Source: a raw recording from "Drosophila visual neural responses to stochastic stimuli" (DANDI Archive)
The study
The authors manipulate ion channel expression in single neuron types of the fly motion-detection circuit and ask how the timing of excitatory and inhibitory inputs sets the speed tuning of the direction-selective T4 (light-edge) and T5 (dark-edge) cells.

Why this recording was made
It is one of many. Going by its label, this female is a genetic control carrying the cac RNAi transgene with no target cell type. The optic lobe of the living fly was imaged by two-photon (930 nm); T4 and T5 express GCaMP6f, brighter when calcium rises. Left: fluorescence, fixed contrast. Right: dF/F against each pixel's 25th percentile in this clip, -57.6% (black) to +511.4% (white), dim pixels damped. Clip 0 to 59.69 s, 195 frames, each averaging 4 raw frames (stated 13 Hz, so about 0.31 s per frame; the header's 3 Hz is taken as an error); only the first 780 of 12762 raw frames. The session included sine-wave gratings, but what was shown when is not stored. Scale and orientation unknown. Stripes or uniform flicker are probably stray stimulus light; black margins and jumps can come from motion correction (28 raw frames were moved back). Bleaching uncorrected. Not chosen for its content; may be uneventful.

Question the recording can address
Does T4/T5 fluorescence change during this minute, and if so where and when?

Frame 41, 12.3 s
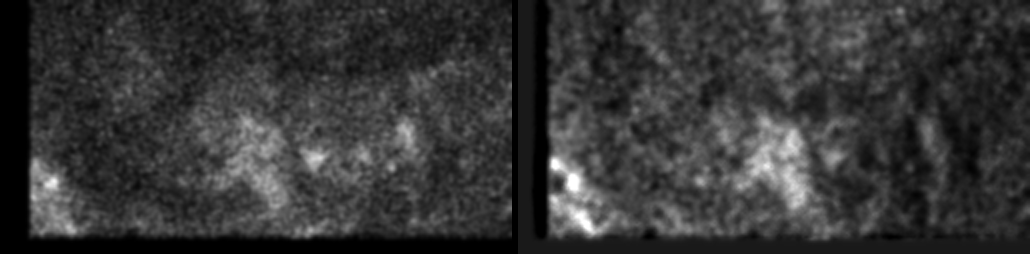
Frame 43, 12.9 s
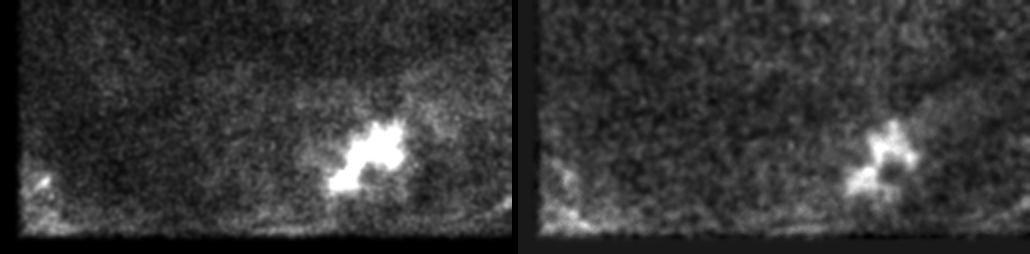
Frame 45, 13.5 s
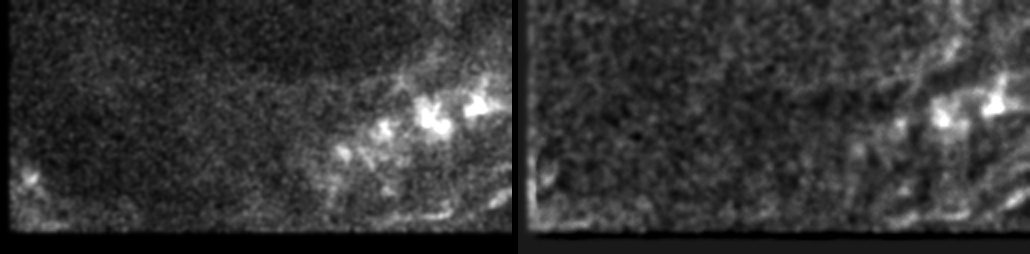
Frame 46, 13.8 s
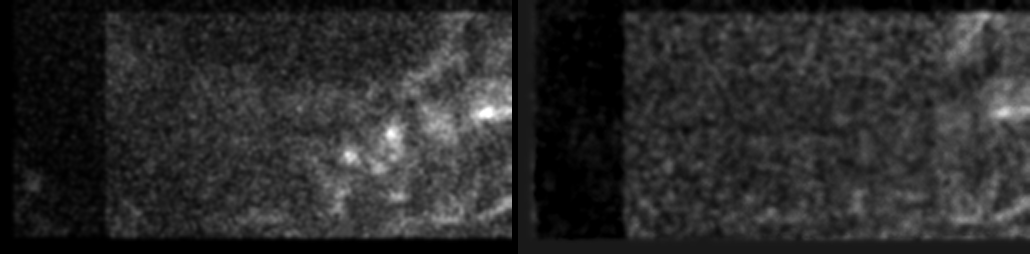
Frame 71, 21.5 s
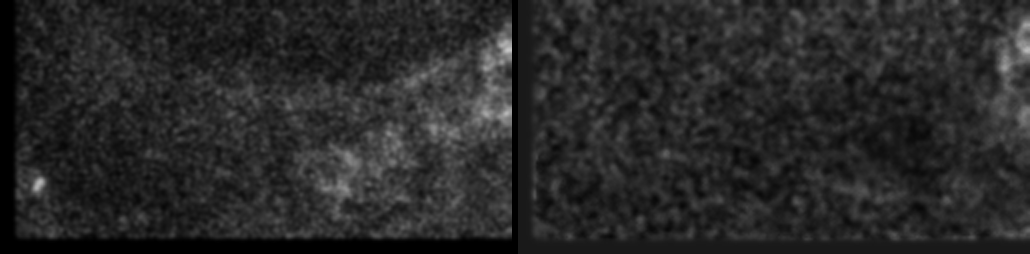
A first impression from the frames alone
Uneven spacing of the four sweeps, against nearly even light changes, gives the strip's place in visual space. Seen: unlabelled tissue starts to brighten or darken near 8.6, 20 to 21.5, 32.9, 46 to 47 and 57.5 s, roughly every 12 s. Calcium sweeps start near 11.4, 23.7, 32.9 and 45.5 s, so gaps between sweeps are about 12, 9 and 12.5 s. Sweeps toward the far end lag the light change by about 3 s; sweeps away from it start with or just before it. Inference: stray light is an accidental edge-position signal, and the far end views the side of the screen where the returning edges enter. A shared global trigger, arousal or a luminance response would not readily give direction-dependent lags. The pattern predicts a sweep toward the far end near 60.4 s, just after the clip, about 15 s after the fourth. The notes give the 12 s rhythm but not this asymmetry.

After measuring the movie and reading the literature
Uneven sweep timing fits edges retracing their path
Four waves of activity crossed the fly's motion-detecting cells, two one way and two back, with uneven timing that fits light and dark edges crossing a screen and returning, and five other flies show the same order, though what was on the screen is not recorded.

What could not be tested comes first. Stimulus logs are not available and the predicted main-movie sweep near 60.4 s is outside the clip. One part of the light argument came out inconsistent: in three of four movies with usable timing, the second dark sweep begins 2.1-2.5 s before detected dimming, while in the main movie it follows by about 1 s. The reader's fourth light time is therefore unsettled.

What is seen is clear. T4 and T5 form a map of visual space, and in this fly activity crosses their strip four times: two sweeps one way (x=100 at 11.46 and 23.77 s) and two back (x=450 at 33.50 and 45.97 s), at 170-200 px/s. Mid-strip gaps are 12.3, 9.9 and 12.4 s; the middle gap changes from 11.6 to 7.8 s along the strip. Sweep order repeats in 5 of 5 other movies for the first three sweeps and 4 of 5 for all four.

After the background brightens, outward bright-edge sweeps arrive 2.0-4.1 s later and returning ones 0.0-0.8 s later, in 5 of 5 movies with usable onsets. If edges retrace their path, outward and return arrival times should sum to one value everywhere. Nine of 11 sums drift by less than one averaged frame; two do not (-0.73 and -0.52 s). Six of 11 intervals exclude zero, so the agreement is approximate. Opposite directions use different depth bands in 5 of 6 flies. The clip's end resembles the first event best in 4 of 6 movies, one marginally, with one tie and one against.

Could processing produce this? Frame averaging limits timing to about 0.31 s, comparable to the drifts but far below the 2-3 s lag difference. Blanked margins affect the far left of main and spoil parts of rec_15982456, but the return sweeps in main occur without jumps. At most 1.4% of main pixels saturate in any frame, which may blunt peaks. Motion or scattered indicator light could distort slopes and the background, and probably limits the light trace. None would give ordered, reversing sweeps on one clock in six flies.

Moving edges going out and back are the best cause (88%), by inference. Polarity, T4 versus T5 and visual angle are untested: crossing time is only 4.5-5.7 s. The source paper was unreadable. The nearest opened paper, PMC8769539, uses ON and OFF edges and maps T4/T5 retinotopy. What is left is a small trick for recovering an unstored schedule, not new biology.

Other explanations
1. Arousal, movement or a common trigger (2%). For: brain motion in some frames. Against: 6 of 6 flies share the clip-locked schedule; bright-edge lag differs by direction in 5 of 5.
2. Brightness response to a whole-field step (3% for the sweeps). For: slow light-locked response dominates in rec_15983073. Against: ordered arrival over about 2 s with reversal. It may explain weaker activity at 9-11 s.
3. Spontaneous tissue wave (<1%). Against: same clock in six flies.
4. Processing artefact (2%). See full report.
5. Other moving pattern: bars, gratings, or edges whose return path or speed differs slightly (5%). For: drift excludes zero in 6 of 11 sums; dark-return light timing does not fit. Against: one pass per background step. Slight differences could also be brain motion, strip curvature or screen distortion; not tested.

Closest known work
Nearest, opened: PMC8769539. GCaMP6f in T4/T5 terminals; ON and OFF full-contrast edges cross the full screen at 20 deg/s in four or eight directions, the four-direction set used to identify terminals; receptive-field centres mapped; T4/T5 called retinotopic, layers direction-specific. Same: cells, retinotopy, layers, likely stimulus class. Differs: stimulus known, pseudo-random order.
PMC13211874, opened: T4/T5 recordings always started with ON and OFF edges in four directions for ROI selection; different laboratory and question.
PMC5047565, opened: topographic maps by direction using gratings; no sweep timing.
PMC5737883, opened: passages read do not report this.
PMC7515906, abstract only: filtered projector stimulus for two-photon imaging.
Left as new: only the practical recovery of an unstored schedule from the movie.

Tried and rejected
Ramp fits to the light: durations 1.8-10.6 s by region. Mirror comparison of bright and dark light profiles: no agreement, scattered GCaMP light present. Light onset in rec_15982456: blanked margins. Rank correlation alone as detector: false highs. Depth profiles in rec_15983073. My earlier statements that the reader's fourth light onset was 1 s late, that S4 follows light by 0-0.6 s, and that sums are constant were too strong and are withdrawn.

